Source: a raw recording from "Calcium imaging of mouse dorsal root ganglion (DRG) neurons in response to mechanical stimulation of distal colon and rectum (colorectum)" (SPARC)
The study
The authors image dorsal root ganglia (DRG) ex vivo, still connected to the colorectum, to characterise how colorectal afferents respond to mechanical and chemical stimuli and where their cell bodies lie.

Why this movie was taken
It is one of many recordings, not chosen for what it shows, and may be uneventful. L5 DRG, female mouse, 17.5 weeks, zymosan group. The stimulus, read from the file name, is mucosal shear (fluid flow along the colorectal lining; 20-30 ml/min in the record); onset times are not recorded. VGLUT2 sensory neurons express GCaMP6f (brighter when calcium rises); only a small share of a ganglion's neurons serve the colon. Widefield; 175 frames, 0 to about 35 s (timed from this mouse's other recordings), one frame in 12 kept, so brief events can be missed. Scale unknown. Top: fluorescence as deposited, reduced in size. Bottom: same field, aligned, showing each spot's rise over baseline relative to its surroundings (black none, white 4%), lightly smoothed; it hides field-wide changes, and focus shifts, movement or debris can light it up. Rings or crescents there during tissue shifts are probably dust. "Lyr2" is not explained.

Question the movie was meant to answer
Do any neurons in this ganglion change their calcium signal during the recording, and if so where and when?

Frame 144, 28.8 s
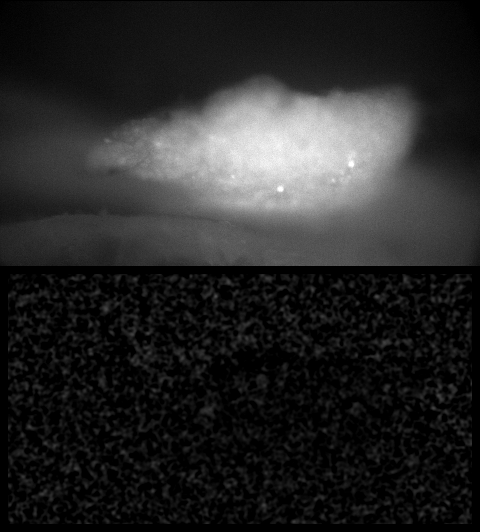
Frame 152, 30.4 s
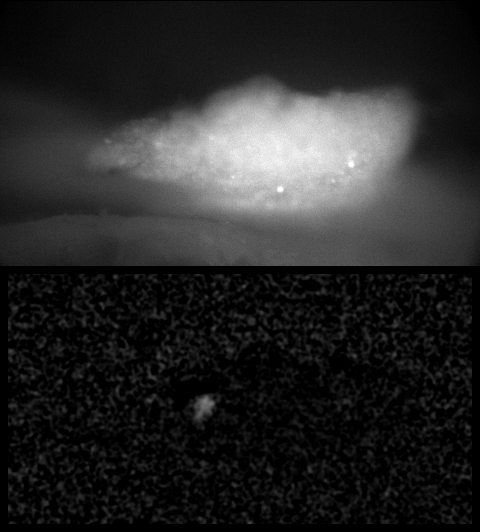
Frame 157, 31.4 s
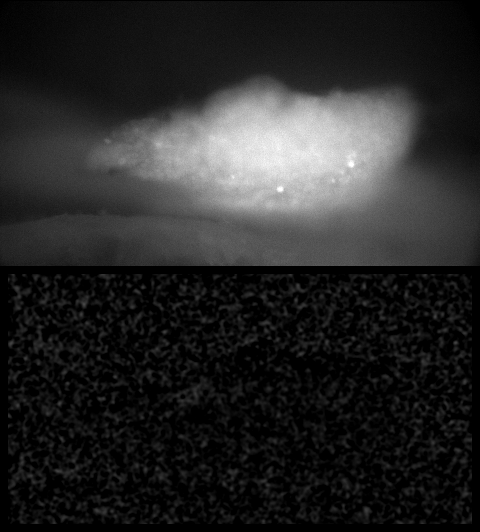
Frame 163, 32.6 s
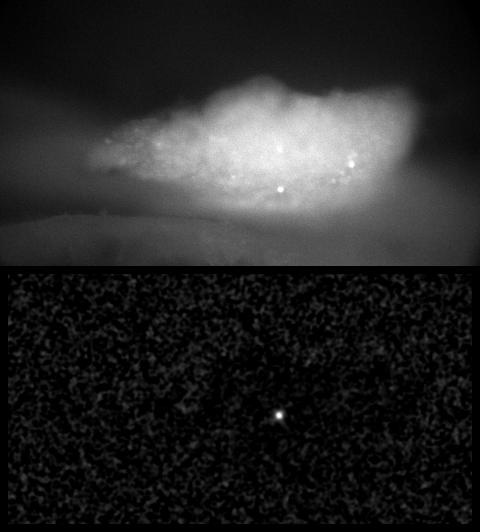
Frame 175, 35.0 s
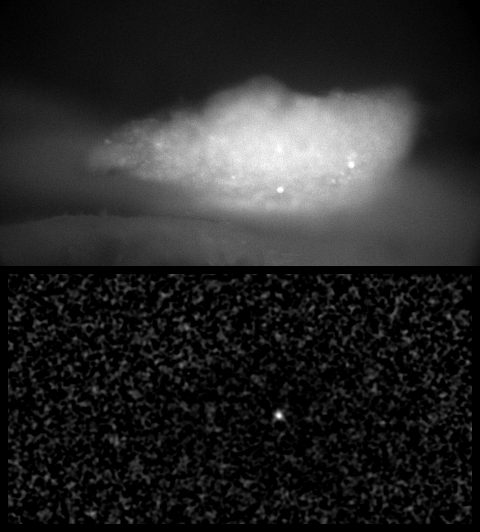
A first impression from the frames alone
Second neuron turns on just before the displacement reverses and stays on to the end. Seen: a compact focus absent at 31.4 s is clear by 32.0 s, at about the map ceiling by 32.6 s, and still bright at 35.0 s. It has no dark partner and stays fixed while the ganglion moves back at 32.4-32.6 s. Inference: it could be an off response as flow stops and the wall relaxes, if tissue displacement lags the fall in flow. It could also be a slow-recruiting afferent that needs some 20 s of shear, or spontaneous firing. Any temporal smoothing in the map could make the onset look slightly early. Persistence beyond the return argues against a response that simply follows flow.

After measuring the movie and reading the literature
A nerve cell lights before tissue springs back
One nerve cell body in a mouse ganglion wired to the gut brightens about one second before the tissue springs back at the presumed end of a fluid-flow stimulus and stays bright to the end of the recording, but it is not shown that the flow caused it.

What cannot be tested comes first: there is no no-flow recording and no valve log, so the cause of this event is unknown. What follows is one strong event, in one cell, in one movie.

That event is real. In the unsmoothed fluorescence the cell is flat for 31 s (sd 0.47%), reaches 2.8% at frame 159 and about 6% by frame 167, and is still 4.6% up at the last frame. It is one compact, cell-sized source whose centre does not move when the tissue shifts. The map's smoothing did not create it; keeping one frame in 12 limits its timing to about 0.2 s.

The deposited file proves to be already motion-corrected, and a black strip records the correction. Adding it back gives a displacement that begins at frame 54 and ends at 163-165. Step pairs 109-110 frames apart occur in all three well-tracked shear movies, at different start frames. I infer that displacement marks a fixed flow period of about 22 s. If so, the neuron starts about 1 s before flow ends.

Does flow drive it? Against: 2 of the 4 active cells in this ganglion's two shear runs fire before displacement; in the other run our neuron is flat at the displacement end (z 0.36) but probably rises weakly about 3.5 s earlier; it is silent to distension; and L5 held 7 of 791 colorectal afferents in the group's earlier survey. For: of 9 onsets listed in three shear movies, 4 lie within 10 frames of a displacement end, where 1.1 are expected (p 0.016), but only 2 lie within 5 frames (p 0.10). Those windows and onsets were chosen after looking, so this is a hint, not a result. The weak event in the other run also came about 18 s after displacement began, against 21 s here, which leaves slow recruitment open, although it soon stopped. Its strength depends on the treatment: z 8.1 with motion regressed out, 5.2 and 2.8 in small shift-matched comparisons.

Ongoing firing remains my best single account, at about 45%; an off response (25%) and slow recruitment (20%) are not excluded. Spontaneous calcium activity in DRG neurons, increased by inflammation, is known from in vivo imaging; one zymosan-group mouse cannot show that zymosan matters here.

The source paper sorts cells by responsiveness; the passages read report no off, delayed or spontaneous firing, and its mice were younger males. The nearest paper is PMC6513768; only the timing of this one event is left as new. Valve logs, trials of different lengths and a no-flow recording would settle it.

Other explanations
Off response to flow stopping, with displacement lagging the valve: about 25%. For: lead only about 1 s; a different cell in the saline S1 movie also starts 3 frames before the end; the 4-of-9 clustering above. Against: 0 of 1 repeat in this cell (z 0.36 at the Lyr1 end); the S1 cell fires again 9 frames after the end; any lag at the end must equal the lag at the start, because the spacing is constant.
Slow recruitment by about 20 s of shear: about 20%. For: about 104 frames (21 s) from displacement start here and about 92 (18 s) for the weak Lyr1 event; silent before displacement in both runs. A shear-only cell would be 'mucosal' in the authors' scheme. Against: in Lyr1 it stops after about 1.4 s with displacement still on, whereas here it outlasts displacement; n = 2, one weak.
Neuron not serving the colon: not separable from ongoing firing here. L5 held 7 of 791 colorectal afferents in the group's 2019 study, all high-threshold muscular.
Motion, focus, display, debris or processing artefact: under 10% in all. The event is in raw frames, compact, fixed in place and begins before the shift.

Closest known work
Nearest: PMC6513768 (opened, results and part of the discussion): same preparation and sensor; 791 colorectal afferents classed by distension and shear. Same: shear-evoked transients in single somata. Differs: 7 of 791 in L5, all high-threshold muscular; nothing on late onset or firing at flow end in the passages read. Left as new: only the timing of one event in one cell, cause unknown.
PMC7991386 (opened): same method; differs as above.
PMC11017743 (opened, keyword passages): in vivo GCaMP6s imaging of L4 DRG; about 10% of neurons spontaneously active in controls, about 32% one day after CFA. Same: calcium rises without stimulus in DRG somata. Differs: in vivo, skin inflammation, not colon.
PMC3791392 (opened, keyword passages): ongoing calcium transients in colonic afferent endings during held stretch; differs in site and stimulus.
Searches for off responses of gut afferents and spontaneous visceral afferent firing gave no direct match in the listed titles and openings.

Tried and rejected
Lyr1 and Lyr2 shear files as two simultaneous planes of one run: displacement starts and ends differ by about 19 frames, and brightness noise shows no clear shared lag.
Tracking the top panel alone: misleading, since the file is already motion-corrected in steps; replaced by strip plus residual.
Distension movies to calibrate neural lag: the largest local signals follow the displacement step and may be artefacts.
Coincidence with displacement end, tested by random onsets: inconclusive, depends on the window.
The flickering left-centre patch of the map: diffuse and intermittent, treated as probable dust, not tested further.
20200322 S1 moved too much for cell scoring; a further L6 shear movie could not be opened.

